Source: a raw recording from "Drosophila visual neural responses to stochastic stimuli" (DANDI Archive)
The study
The authors image neurons of the motion-detection circuit in the optic lobe of living fruit flies by two-photon microscopy while the flies view visual stimuli. They alter ion channel expression in single cell types to ask how the timing of excitatory and inhibitory inputs affects the speed tuning of the direction-selective T4 (light-edge) and T5 (dark-edge) cells.

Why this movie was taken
It is one of many recordings in the collection, not chosen for what it shows. Going by its label, this female is a genetic control: cac RNAi transgene with no target cell type. T4 and T5 carry GCaMP6f (brighter when calcium rises). Left: fluorescence, fixed contrast. Right: dF/F against each pixel's 25th percentile in the clip, from -82.6% (black) to +587.5% (white), dim pixels damped. The clip covers 0 to 59.69 s (raw frames 1-780 of 12762, four averaged per frame, about 0.31 s each; 13 Hz assumed). Sessions included sine-wave gratings, but stimulus identity and times in this clip are not stored. Scale not recorded. Frames appear already motion-corrected; black margins and jumps can remain. Horizontal stripes or uniform flicker are probably stray stimulus light.

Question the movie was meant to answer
Do the fluorescence signals of T4 and T5 change over this minute in a control fly and, if so, where and when?

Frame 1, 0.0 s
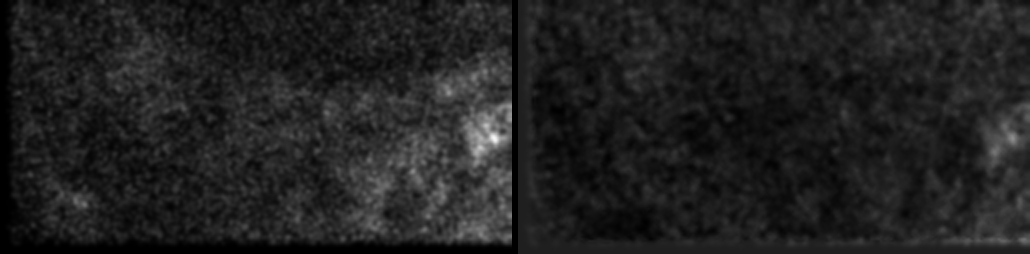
T4 and T5 are the fly's first strongly direction-selective motion detectors. T4 dendrites in the medulla compare excitatory and inhibitory inputs from neighbouring points in the visual field to detect moving light edges, and T5 dendrites in the lobula do the same for dark edges. In other work, both send axons to the lobula plate, where four layers each receive the terminals tuned to one cardinal direction. When a preferred edge passes, the cell depolarises, voltage-gated calcium channels open and GCaMP6f brightens. cac encodes the pore-forming subunit of one such channel. With no cell type targeted, the RNAi should leave the channel in place, so this fly gives the reference against which altered input timing can be judged.

At the start most of the labelled neuropil is quiet, with faint, grainy GCaMP6f fluorescence and dF/F close to baseline. One cluster of processes at the edge of the field is brighter and also stands well above its own later baseline, so its calcium is probably raised already, rather than the cluster simply holding more indicator. A small shift of the tissue could contribute, and a single frame cannot separate a visual response from spontaneous activity. The frame alone does not identify the layer, or tell T4 from T5.

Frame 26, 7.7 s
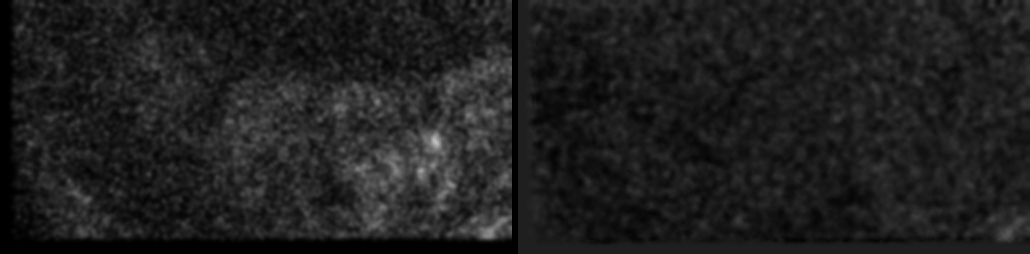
T4/T5 calcium rises in small patches at different times rather than across the whole neuropil. The edge cluster drops most of the way to baseline by 0.3 s, and a neighbouring cluster further into the neuropil brightens over the next two seconds. The neuropil border and a distant bright spot barely move, so a rigid tissue shift is unlikely and a local calcium change fits better.

The second cluster stays modestly raised, with dF/F of roughly 20-60%, until about 3.7 s and is back at baseline by 5 s, leaving one persistent bright point. GCaMP6f decays within a fraction of a second to about a second, so those seconds probably reflect continued or repeated calcium entry. The remaining point stays near its own baseline, so it may simply hold more indicator. A separate patch in mid-neuropil brightens from about 4.9 s and has faded by 6.5 s, and a small group at the lower edge peaks near 6.8 s and is weakening by 7.7 s.

T4 and T5 terminals are retinotopic, so edges crossing different parts of the visual field could recruit them in turn. Spontaneous activity remains possible, because stimulus times are unknown.

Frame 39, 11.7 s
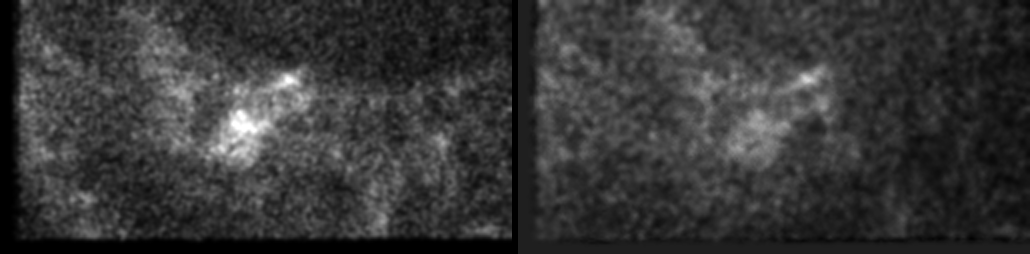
T4/T5 calcium now probably answers the start of a visual stimulus, first in a fixed mid-neuropil group and then in processes beside it. The lower-edge group fades by 8.3 s as a spot farther along that edge brightens. From 8.9 s a mid-neuropil cluster rises, reaching about twice its baseline by 9.8 s together with a bright spot at the neuropil border, and it is still climbing at 11.7 s. That duration outlasts GCaMP6f decay after one brief calcium rise, so input is probably sustained or repeated.

The faint signal in the dark tissue beyond the border also climbs between about 8.3 and 10 s, which would fit stray light from a brightening screen. Other flies of this collection also brighten in fixed patches from about 8.3-9 s, so spontaneous activity explains the timing poorly.

The border spot dims at 11.1 s and recovers by 11.7 s while the deeper cluster stays bright, suggesting separately driven processes. At 11.4 s a new patch lights up between the central cluster and the outer band, and it is already weaker at 11.7 s. A moving pattern that has begun to recruit terminals in turn would explain this, though a slight focus shift could add to the blurred border.

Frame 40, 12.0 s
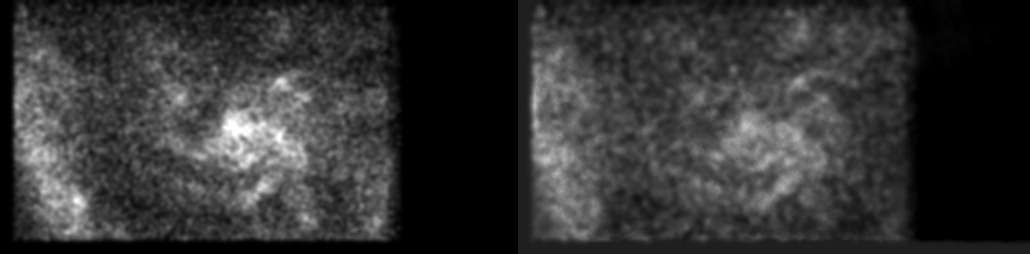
A front of T4/T5 calcium is probably crossing the neuropil. The patch lit at 11.4 s has dimmed, the central cluster stays bright and shows curved extensions, and the outer band at the opposite edge jumps to about 270% above its baseline at its brightest. In another fly of this collection, with altered Mi1 cells and no lost field, an outer band and a central cluster flare at this same moment. A shared visual stimulus therefore explains the sudden change better than a jerk of this one brain.

About a quarter of the imaged area is lost at the far end, yet the tissue still in view stays within about 1% of the field of where it was. The loss is thus more likely a failed alignment than a real displacement by that distance.

Diffuse GCaMP6f signal blurs the border, so a small change of depth may contribute, and fine detail in dF/F is less reliable here than the overall rise.

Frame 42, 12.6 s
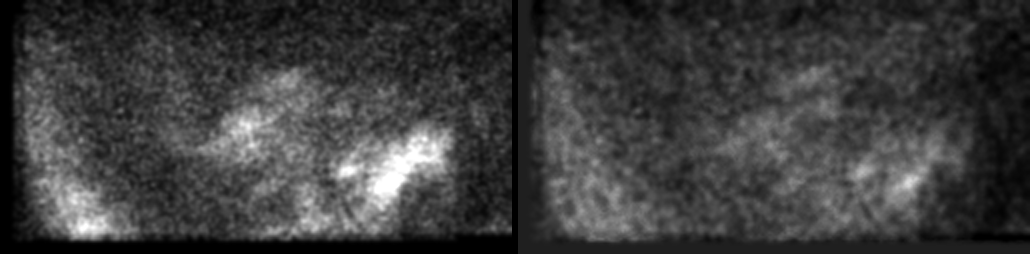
The T4/T5 wave moves on toward the far end of the neuropil. The outer band peaks at 12.3 s, at about 350% above baseline in its brightest parts, and a compact spot appears in deeper neuropil that was imaged but dim at 12.0 s. By 12.6 s an elongated band of deep processes beside that spot has become brightest, averaging about 165% above baseline, while the central cluster dims. Places that brighten and fade in order within about half a second fit neighbouring retinotopic terminals driven in turn by a moving edge.

The field was also cut along its other axis at 12.3 s, and most of it has returned by 12.6 s. Most of the band's site was outside the imaged area at 12.0 s, so its onset is unknown, and its abrupt outer end follows incomplete coverage rather than anatomy. Tissue that stays in view shifts by at most about 2% of the field, too little to carry the activity from one site to the next, though blurring from averaged, misaligned frames is likely.

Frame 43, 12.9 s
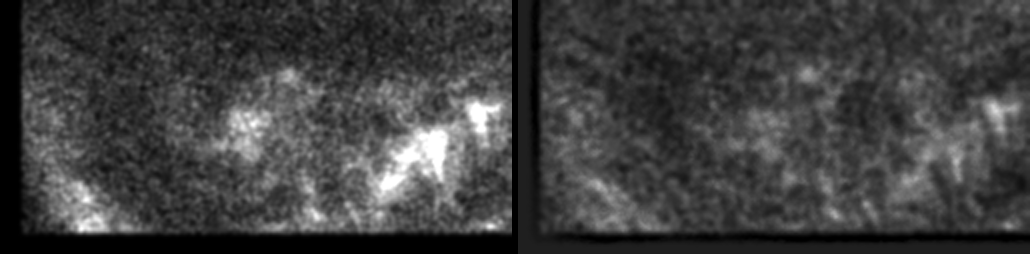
The wave of T4/T5 calcium reaches the far end of the neuropil. The smeared band resolves into separate clumps of deep processes, which average nearly 190% above baseline and are two to three times as bright as at 11.7 s, before the wave arrived. Further out along the same line, a compact branched cluster also stands about 200% above its baseline, while the central cluster has fallen from its peak. With the tissue nearly in register, a rise this large within about a second fits calcium entry better than indicator content or displacement.

One clump tapers into a thin extension, so these could be axon terminals or branches with a connecting neurite. The neuropil border beside them takes much less part, so the wave runs in a deeper stratum. In other work T4 and T5 terminals are sorted by preferred direction into four lobula plate layers (PMC5582866), and one such layer could carry this wave, though the frame does not identify it. The branched cluster's site was not fully covered at 12.6 s, so its exact onset was missed.

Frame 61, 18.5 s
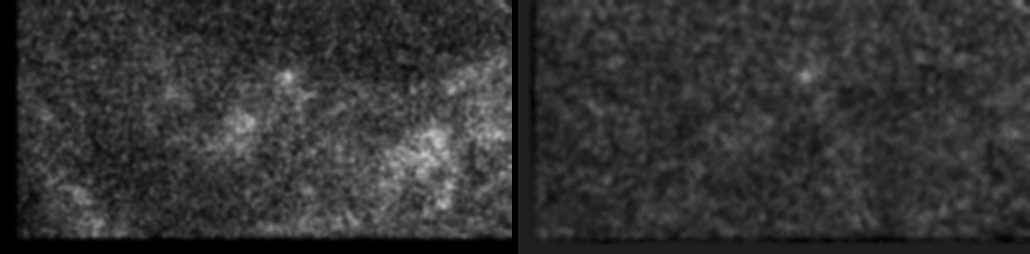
The T4/T5 wave ends at the far end of the neuropil, and calcium then falls. The branched cluster is brightest at 13.2 s, after the deep clumps at 12.9 s and the central cluster at about 12 s, so activity has crossed the neuropil in under two seconds. By 13.8 s the clumps are down to about 60% above baseline while keeping their places, which fits GCaMP6f decay after brief calcium entry. The far cluster stays about 100% above baseline for several more seconds, so some input probably continues there.

A group of processes near the border, beside the central cluster, then brightens from about 14.8 s. It is strongest near 15.4-15.7 s, still raised at 16.6 s and mostly faded by 17.5 s, while the border holds its position. Local calcium entry therefore fits better than movement. The central cluster rises only weakly, so the two probably receive different drive. A small point remains slightly raised at 18.5 s. Whether a stimulus or spontaneous activity caused this second rise is unknown.

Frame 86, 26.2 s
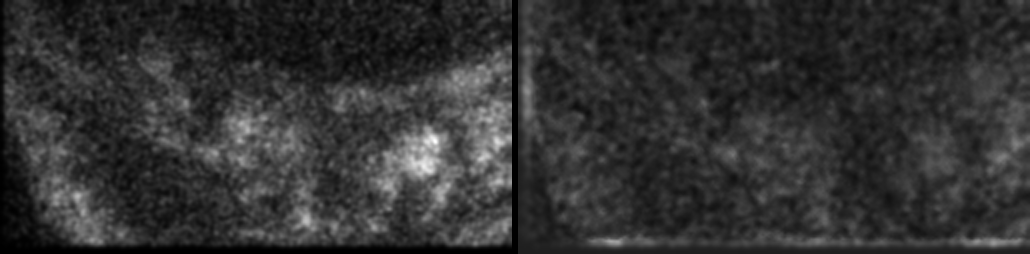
T4/T5 calcium stays low for about four seconds, then a second wave crosses the neuropil in the same direction as the first. The small point near the border is back at baseline by 19.7 s and the neuropil stays dim through 22.2 s. At 23.7 s a group of processes between the central cluster and the outer band brightens. Activity reaches the central border at 24.3 s, two patches at 24.6 s, one on the border and one deeper, and the far-end clumps and border strip by 24.9-25.2 s. By 25.8 s the strip has lost most of its rise. Each site lights and fades in turn over about 1.5 s, as a moving edge would drive retinotopic terminals, and several other flies show a wave in this direction at the same time, so a shared stimulus is the likely cause.

Signal in the dark tissue beyond the border falls gradually from about 21 to 27 s, whereas it rose before the first wave. If this is stray screen light, a dark edge probably sweeps now, which would favour T5, and a light edge swept before, favouring T4.

Coverage also drifts, and the outer band and oblique strand are clearer by 26.2 s. The broad, modest brightness left at the end therefore probably owes something to focus.

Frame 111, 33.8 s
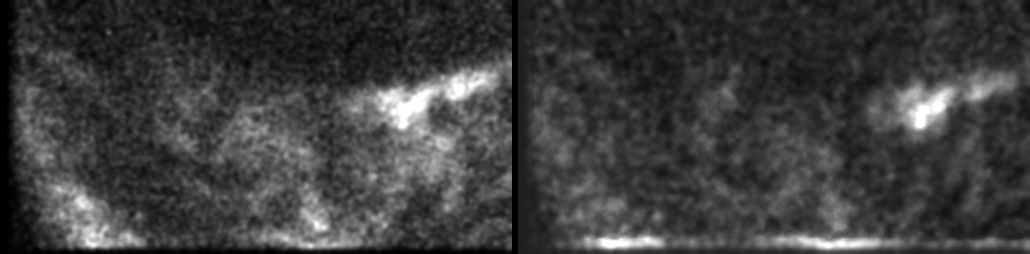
T4/T5 processes stay mostly near baseline for about six seconds, then a third wave enters along the neuropil border from the far end. The clumped processes deeper in the neuropil brighten slightly near 27 s and fade by 32.6 s with modest dF/F, so much of their standing brightness probably comes from indicator content and focal plane.

At 33.2 s the border lights up at its far end. By 33.8 s the bright strip exceeds 400% above baseline at its brightest, and its leading end has advanced by about a sixth of the field. The border keeps its line and a small deeper process holds its place, so calcium rising in neighbouring terminals in turn fits better than displacement. This front runs opposite to the two earlier waves. It hugs the border, whereas the first wave ran deeper. Oppositely tuned T4/T5 terminals in adjacent lobula plate layers would explain both differences, though the layers are unidentified. Other flies show a front in this direction at the same time, which points to a shared stimulus.

Signal in the dark tissue beyond the border starts to climb again, which would fit a light edge and hence T4. The bright dF/F line at the lower margin follows the edge of coverage and is not reliable evidence of calcium.

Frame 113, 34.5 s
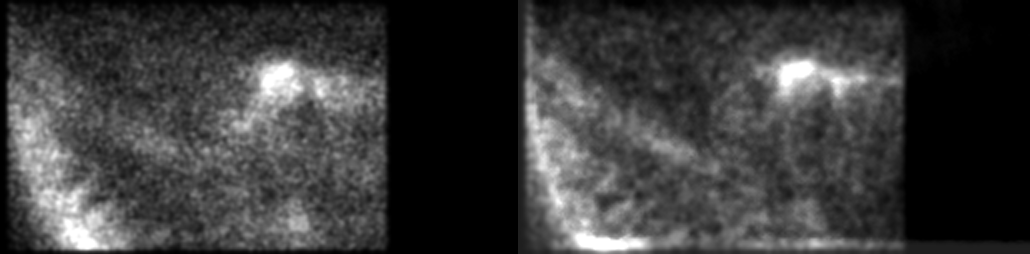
The third T4/T5 wave continues along the neuropil border, away from the far end. The strip's brightest part moves on at 34.2 s and forms a compact cluster at the central border by 34.5 s, above 500% over baseline at its brightest. It has covered about a third of the field in 0.6 s, while the outer band shifts by only about 1%, so calcium rising in successive terminals fits far better than a sideways jerk of the brain.

About a quarter of the imaged area is lost on the same side as at 12.0 s. The repeated size and side suggest that alignment failed again, perhaps because the travelling activity itself misled it. Averaging of misaligned frames, with the wave's own progress, probably explains the smear at 34.2 s.

The outer band and oblique strand brighten together as the wave comes nearer. The outer band also flared during the first wave, so these processes may be responding too, although a small change of depth could contribute.

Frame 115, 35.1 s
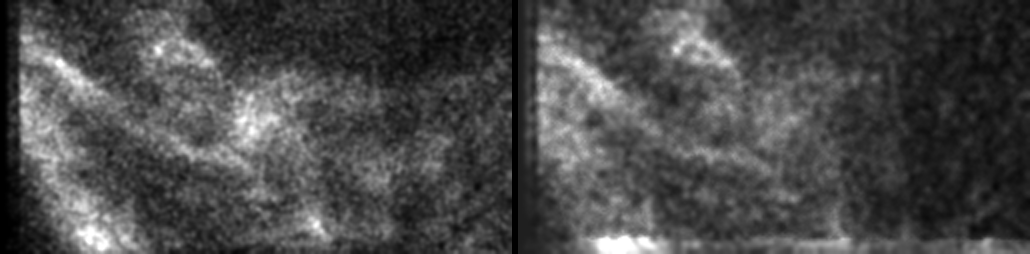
The third T4/T5 wave leaves the central border and reaches the processes nearest the outer band. The compact border cluster collapses to diffuse GCaMP6f signal by 34.8 s, just as the oblique strand climbs to more than three times its baseline and a patch beyond it sharpens. By 35.1 s that patch is a curved group at its brightest. The front has therefore travelled from the far end across the neuropil in about two seconds, in the opposite order to the first two waves. The quick loss behind it fits GCaMP6f decay after a brief calcium rise.

The strand is now long and continuous, perhaps an axon bundle or a thin neuropil layer cut obliquely. The inner cluster is also well above its baseline, at about 130%, so it probably takes part in the response.

The lost field has mostly returned by 35.1 s and lies near baseline, so the far end, where the wave began, has already quietened. A faint seam shows that coverage there is still incomplete, and a slight change of depth may add to the redrawn outlines.

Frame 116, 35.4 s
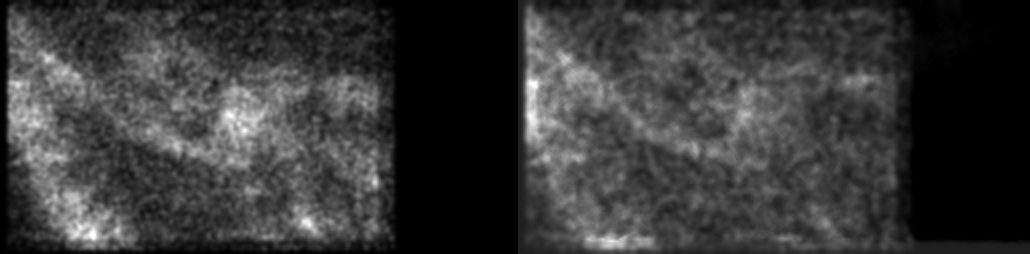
T4/T5 calcium is falling where the third wave last passed. The curved group of processes loses its sharp outline and the oblique strand dims a little and breaks up, as expected once an edge has moved beyond their receptive fields. The inner cluster is still bright and remains well above its baseline, at about 140%, so its terminals are probably still driven or have yet to clear calcium.

About a quarter of the imaged area is lost again, yet the strand, the inner cluster and a small spot at the lower edge stay within about 1-2% of their places. This probably repeats the earlier alignment failure rather than a real displacement of the brain, though blur from averaging misaligned frames, or a slight depth change, could contribute to the fading.

A patch near the cut-off end brightens slightly, but it could be newly focused tissue. The strongest dF/F lies along a coverage margin and is not reliable evidence of calcium.

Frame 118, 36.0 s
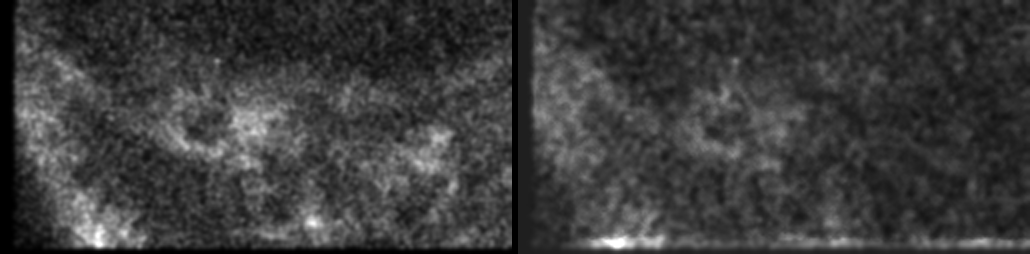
T4/T5 calcium goes on falling after the third wave, and the processes that return to view at the far end show no clear rise. The inner half of the oblique strand fades and the outer band dims, as calcium clearance would predict. The inner cluster is still about 125% above baseline at 36.0 s, so it remains the most active part of the central neuropil. Its neighbours form a clearer ring around a dark gap, perhaps a trachea or unlabelled tissue, which suggests that a small depth change is mixed in.

The lost quarter of the field is covered once more. Its dimness at 35.7 s, ending at a straight seam, fits only some of the averaged frames covering it, so the brightening there by 36.0 s is not a response. A clump of processes in this regained area is bright in raw GCaMP6f fluorescence but only about 35% above baseline, so it probably holds much indicator rather than responding strongly now. The bright lower-margin line remains unreliable.

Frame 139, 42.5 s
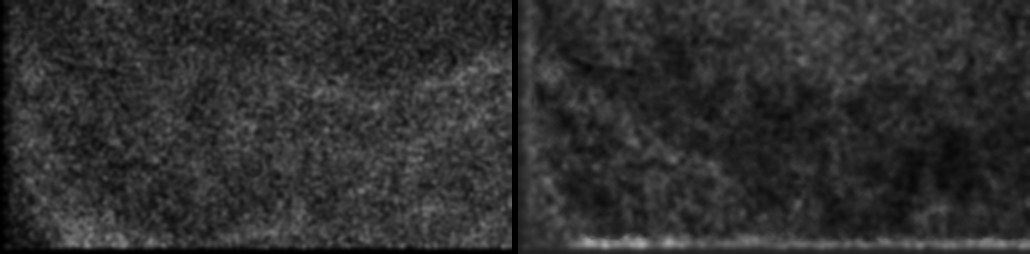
T4/T5 calcium probably wanes slowly after the third wave while the labelled processes also drift out of focus, with no new local response during these six seconds. The inner cluster falls steadily, from about twice its baseline at 36.6 s to little above it by 42 s. The ring beside it breaks up first, by 38.2 s, and the cluster becomes diffuse by 39.4 s. The clump at the far end keeps some structure until about 41.2 s, but is lost by 42.5 s.

GCaMP6f decay after one calcium rise should be faster than this, so fading input probably holds the signal up early on. In another control fly, active patches also decline over several seconds after this time. The outlines of separate groups dissolve too, however, which fits a depth change in the later part.

By 42.5 s much of the neuropil lies below baseline, including the clump's site. The dark tissue beyond the border sits slightly above baseline, but it has held that level since about 36 s, so it did not gain what the neuropil lost. Low signal here therefore does not show that T4 and T5 are silent.

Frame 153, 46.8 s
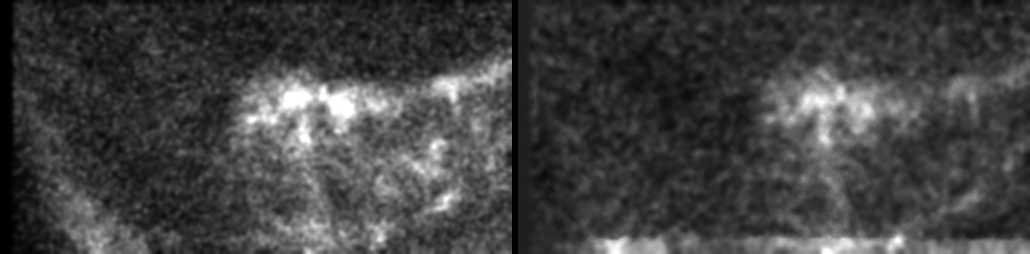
The T4/T5 processes partly come back into focus, and then a fourth wave of calcium runs along the neuropil border from the far end. Faint structure appears at 43.1 s, is lost near 44.0 s and returns by 45.2 s near baseline, which supports a depth change in the earlier fade. A small group at the central border brightens briefly at 44.6-44.9 s.

From 45.8 s the far-end border strip and thin branched processes deeper in the neuropil light up, and by 46.2 s the strip exceeds 400% above baseline at its brightest. The front moves along the border at 46.5 s and by 46.8 s forms a bright central cluster with an extension running inward, while the far end weakens. It crosses about a third of the field in one second. The outer band and border line stay nearly in place, so successive calcium entry into neighbouring terminals fits much better than movement.

This repeats the direction and border path of the wave at 33.2-35.1 s, and other flies show a wave in the same direction at this time. A shared moving stimulus is therefore likely, and spontaneous activity is not. Branches that change outline may still reflect a small depth change.

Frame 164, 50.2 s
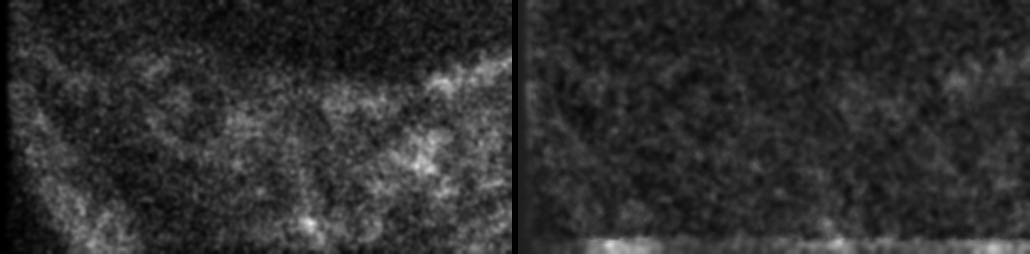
The fourth T4/T5 wave passes the centre, moves on toward the outer-band side and dies away. At 47.1 s activity spreads from the central border cluster into adjoining processes that were dark at 46.8 s, and by 47.4-47.7 s a group still further along is brightest while the cluster has lost most of its GCaMP6f signal. Sites that peak one after another along the same path fit a front of calcium entry, and the quick loss behind it fits indicator decay. The outer band and far-end border stay nearly in place.

Signal in the dark tissue beyond the border falls between about 47 and 49.5 s, as it did around the second wave. If it is stray screen light, both of these were probably dark-edge sweeps, which would favour T5, whereas the first and third came with rising light and would favour T4.

From 48.0 s the remaining processes fade slowly toward baseline, with no new strong local response. A clump deeper at the far end stays bright in raw fluorescence, most clearly at 49.5 s, but only about 40% above its baseline, so it probably holds much indicator.

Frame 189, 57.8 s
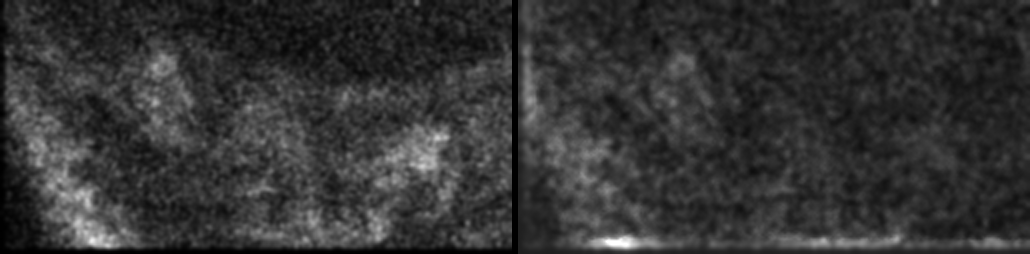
T4/T5 calcium stays low through most of this interval, then probably rises widely from about 57.2 s. The deep clump keeps its place and split shape through 54.2 s with little dF/F, while the far-end border processes gradually fade.

By 55.1-55.4 s the clump, the outer band and most neuropil structure have dissolved together, and a small curved process appears at the lower edge. A brief depth change explains this better than a shared calcium fall, and it recurs at 56.9 s. The clump is back near baseline between and after these lapses, which strengthens the view that it is indicator-rich rather than strongly active.

A curved group of processes near the border, on the outer-band side, brightens at 56.0 s while the clump is in view again. It persists to 56.6 s and is bright once more at 57.5-57.8 s, so local calcium entry is plausible there.

From 57.2 s the outer band and much of the neuropil brighten together and the dark tissue beyond the border starts to gain signal, as happened from 8.3 s. Other flies also brighten from about 57 s. A new stimulus has therefore probably begun, although return to focus adds to the rise.

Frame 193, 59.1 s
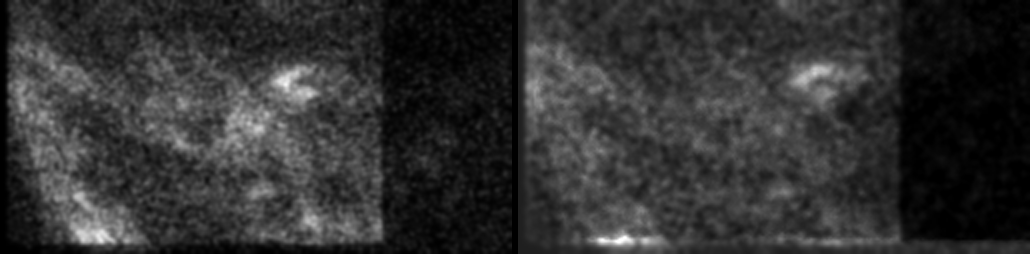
T4/T5 calcium rises in one small group of processes at the central neuropil border, probably as part of the response that began near 57 s. The group is faint at 58.5 s, stands well above its own baseline by 58.8 s, and at 59.1 s is brighter still in raw GCaMP6f fluorescence, with a curved, forked shape. Processes at this same part of the border brightened at 9.8-10.5 s, soon after an earlier rise of signal in the dark tissue, so the same terminals may be answering a repeated stimulus.

The rise begins while the deep clump and outer band are nearly in place, so local calcium entry fits better than displacement. Movement or depth could still change which branches of the fork are in focus. Processes just deeper brighten more weakly, while the earlier border patch fades into its surroundings.

The far-end quarter darkens at a straight seam at 59.1 s while the rest of the tissue stays within about 1% of its place. That loss has the same side and size as before, so it is probably another alignment failure with incomplete coverage rather than a jerk of the brain or a calcium fall.

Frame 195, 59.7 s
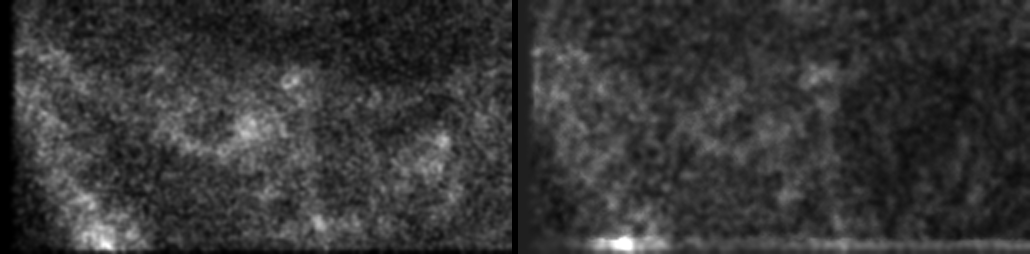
Calcium in the forked group of T4/T5 processes at the central border probably falls back towards baseline, so its rise lasted only about a second. The fork is already dimmer and split into two spots at 59.4 s, and only a small, modestly raised spot remains by 59.7 s. That speed fits GCaMP6f decay after calcium entry stops. The cluster just deeper keeps its place and much of its raw brightness, which favours a local calcium fall over wholesale displacement, though a small change of depth could have removed one branch from view.

The far-end quarter returns in steps, faint at 59.4 s and fully covered by 59.7 s, with the deep clump in its old place and no strongly raised dF/F. This supports incomplete coverage, rather than calcium loss, behind its earlier darkness. The bright spot where the outer band meets the lower margin is unreliable as a response.

Over this minute, the strongest T4/T5 activity was four brief waves that crossed the neuropil, two in each direction, at times when other flies showed waves too. Moving visual edges are the likely cause. The smaller local rises remain harder to explain.

